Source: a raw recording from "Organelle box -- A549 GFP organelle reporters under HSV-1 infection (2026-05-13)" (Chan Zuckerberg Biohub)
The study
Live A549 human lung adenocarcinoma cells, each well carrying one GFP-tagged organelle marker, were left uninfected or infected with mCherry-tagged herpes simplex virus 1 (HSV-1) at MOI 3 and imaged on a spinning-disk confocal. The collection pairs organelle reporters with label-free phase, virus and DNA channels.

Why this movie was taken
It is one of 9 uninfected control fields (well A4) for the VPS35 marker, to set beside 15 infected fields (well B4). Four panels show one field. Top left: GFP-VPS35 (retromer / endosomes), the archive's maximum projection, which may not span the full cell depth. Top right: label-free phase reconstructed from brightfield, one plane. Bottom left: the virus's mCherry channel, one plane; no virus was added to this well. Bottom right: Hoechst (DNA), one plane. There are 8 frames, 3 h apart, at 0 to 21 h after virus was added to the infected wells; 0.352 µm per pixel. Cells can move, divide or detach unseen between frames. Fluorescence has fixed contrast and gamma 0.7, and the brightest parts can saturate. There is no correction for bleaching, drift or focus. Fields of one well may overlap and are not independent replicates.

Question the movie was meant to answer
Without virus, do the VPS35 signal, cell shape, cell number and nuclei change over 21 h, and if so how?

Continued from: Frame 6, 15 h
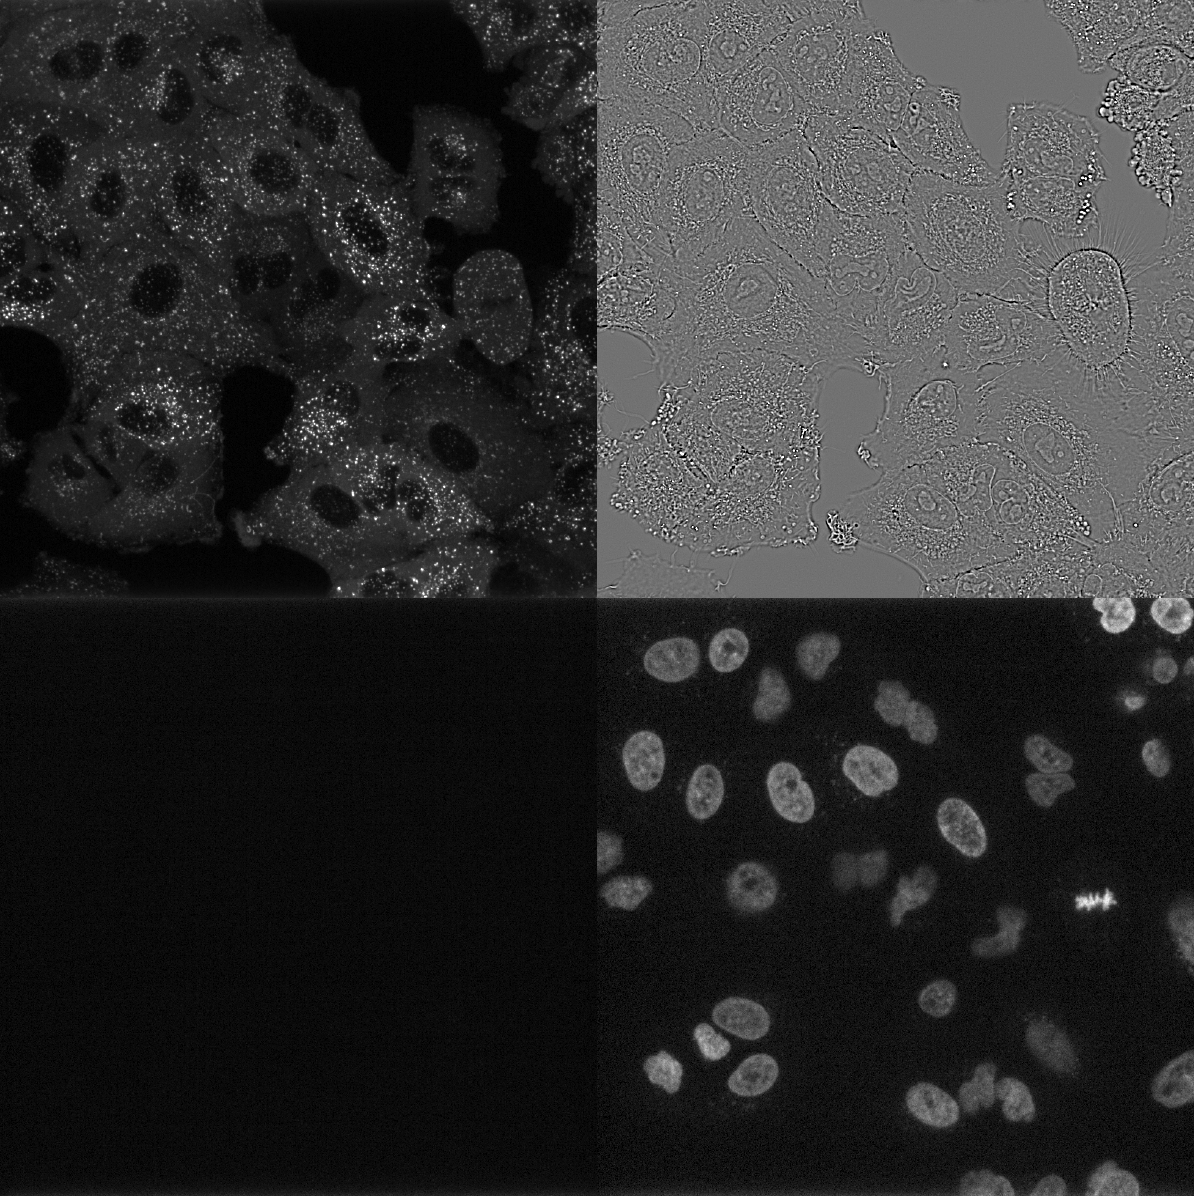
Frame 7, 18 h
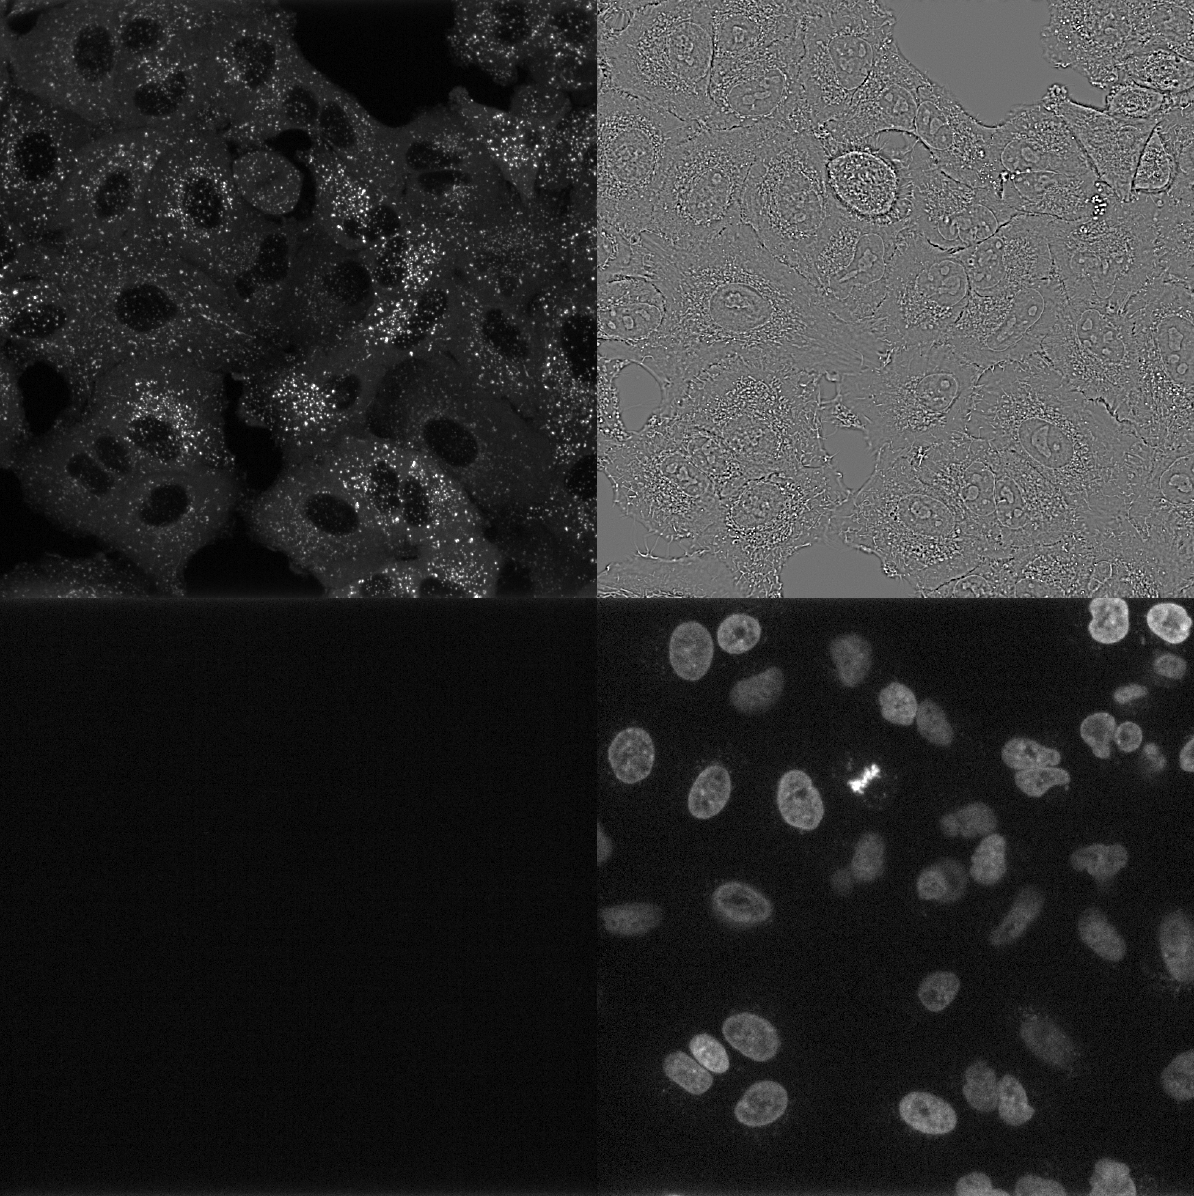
The uninfected cells are still dividing and flattening, packing the islands into a nearly continuous sheet. The metaphase cell right of centre has apparently completed division: two interphase nuclei occupy its place in flat cells. It was flat at 12 h and rounded at 15 h, so chromosome segregation and respreading fit within 3 h, and the whole round trip within 6 h. An upper-central cell with a smooth oval nucleus at 15 h has rounded into metaphase. VPS35 haze fills its nuclear space and a small gap opens beside it, probably as it pulls away from its neighbour.

Below it, one large nucleus in a puncta-rich cell has apparently given way to two smaller, lobed ones, suggesting another unseen division. The lower-left pair's nuclei have become smooth and closely apposed, supporting post-mitotic re-expansion. Near the upper right, the compact cells have lost their blebs, which argues against progressive death. A broad, puncta-rich cell with a lobed nucleus and a small round one beside it now fills the channel there; it may be a spread daughter or a neighbour that moved in.

About thirty nuclei have become more than forty, including any that migrated in. VPS35 remains punctate in interphase cells, with perinuclear clusters in several, and mCherry stays empty.

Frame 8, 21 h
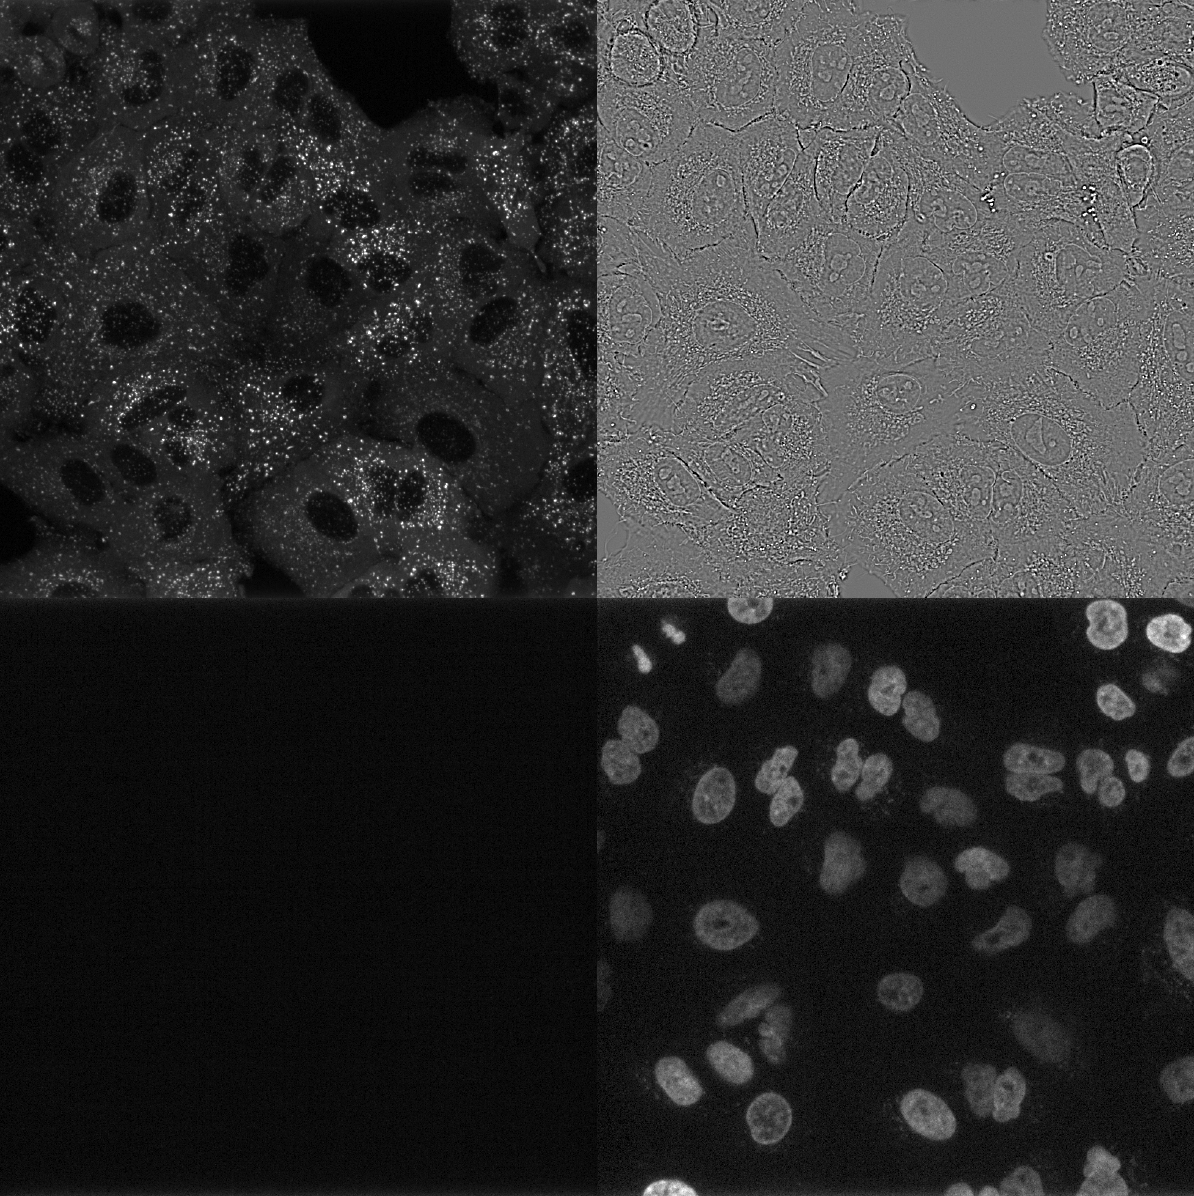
The uninfected sheet has another burst of division. In the upper left, an interphase cell has become two rounded cells with separate, condensed chromatin masses, fitting telophase. VPS35 haze fills both, and their finer, dimmer puncta gather on the side of the chromatin away from the sister, probably near the spindle poles. The upper-central metaphase cell is now two cells with a boundary between them; their nuclei again exclude VPS35, as expected once envelopes re-form. Single nuclei at the left edge, left of that pair and in the lower-left island have each given way to two smaller ones, probably further unseen divisions. Some are lobed, as earlier daughters were.

Spreading has filled the left-border and central gaps, while the upper opening persists. Nuclei now number about fifty, against about thirty at the start, including any migrants.

VPS35 stays punctate in interphase, with varying brightness and perinuclear clustering, and mCherry stays empty. Its mean signal over cell-covered area is about a fifth lower than at 0 h, which spreading, dilution by division or bleaching could cause, while the punctate share is unchanged at about a third. The virus-free baseline is therefore proliferation and crowding, with transient rounding and irregular nuclei but no evident sustained retromer redistribution.

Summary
In these uninfected A549 cells, VPS35 sits mainly in scattered puncta, probably endosomal retromer, over a dim cytoplasmic haze. Retromer is known from other work to rescue cargo from degradation (PMC5577995), so stable puncta suggest ongoing endosomal organisation, though sorting itself was not measured. From 0 to 9 h the cells spread, ruffled and joined their islands, while nuclear number stayed near 30. A bar of chromatin at 9 h, replaced by two nuclei at 12 h, marks the first clear division in this field. Mitoses then accumulated: prometaphase and prophase at 12 h, a tethered metaphase cell at 15 h, another metaphase at 18 h and probable telophase at 21 h. Cells rounded by metaphase, VPS35 haze entered the former nuclear space, and the daughters had flattened again by the next frame, 3 h later, with nuclei excluding VPS35. By 21 h about 50 nuclei filled a nearly continuous sheet, with a few openings left at its margins.

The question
Yes for cell shape, cell number and nuclei. Spread islands became a packed sheet, with coverage rising from about 63% to 93% of the field. Nuclei rose from about 30 to 50, roughly 1.7-fold, including any migrants; nearly all the gain came after 9 h. Mitotic chromatin appeared from 9 h and small, paired or lobed daughter nuclei from 12 h, though some lobed nuclei were present at 0 h. For VPS35, the pattern held but the level fell slightly: mean signal over cell-covered area dropped about a fifth (mostly by 12 h), while the punctate share stayed at 32–33% and perinuclear enrichment showed no trend. Three other control fields of this well showed the same decline (22–28%) with a stable punctate share. Spreading, dilution among daughters and bleaching could each contribute and cannot be separated here. In one infected field examined for contrast, the signal fell by more than half, the punctate share dropped from 32% to 25% and coverage shrank, so the measures can detect a real change. The empty mCherry channel gives no sign of infection.

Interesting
First, nuclear number here was flat for about 9 h, then rose quickly, but this is probably chance in a small field rather than a well-wide arrest. Another control field held two cells in late mitosis at 0 h and a metaphase cell at 3 h, and a third had a separating pair at 3 h. Automated counts rose from 30–34 to 45–58 in the three others, with different timing. A mild early delay from plating, handling or dye is not excluded; counting all nine fields and using a FUCCI reporter, with and without Hoechst or light, would test it.

Second, the punctate share of VPS35 fell from about 31–37% around the nucleus before mitosis to about 25% in two metaphase cells, and recovered to 30–35% in their daughters. Retromer may partly leave endosomes during division, since clathrin-mediated uptake is known to shut down in early mitosis (PMC3924242), or rounding may thicken the haze and put puncta outside the projected depth. In telophase, fine puncta gathered on the probable pole side of the chromatin. Confidence is low with so few cells; full-depth stacks with an endosome marker, plus FRAP, would separate these.

Third, a lower-right nucleus, lobed from 0 h, was two abutting nuclei by 12 h and they stayed adjacent to 21 h, with no mitosis seen. It could be division with little separation, failed cytokinesis or separating lobes. I cannot choose; a membrane label and lamin reporter at 5–10 min intervals would.

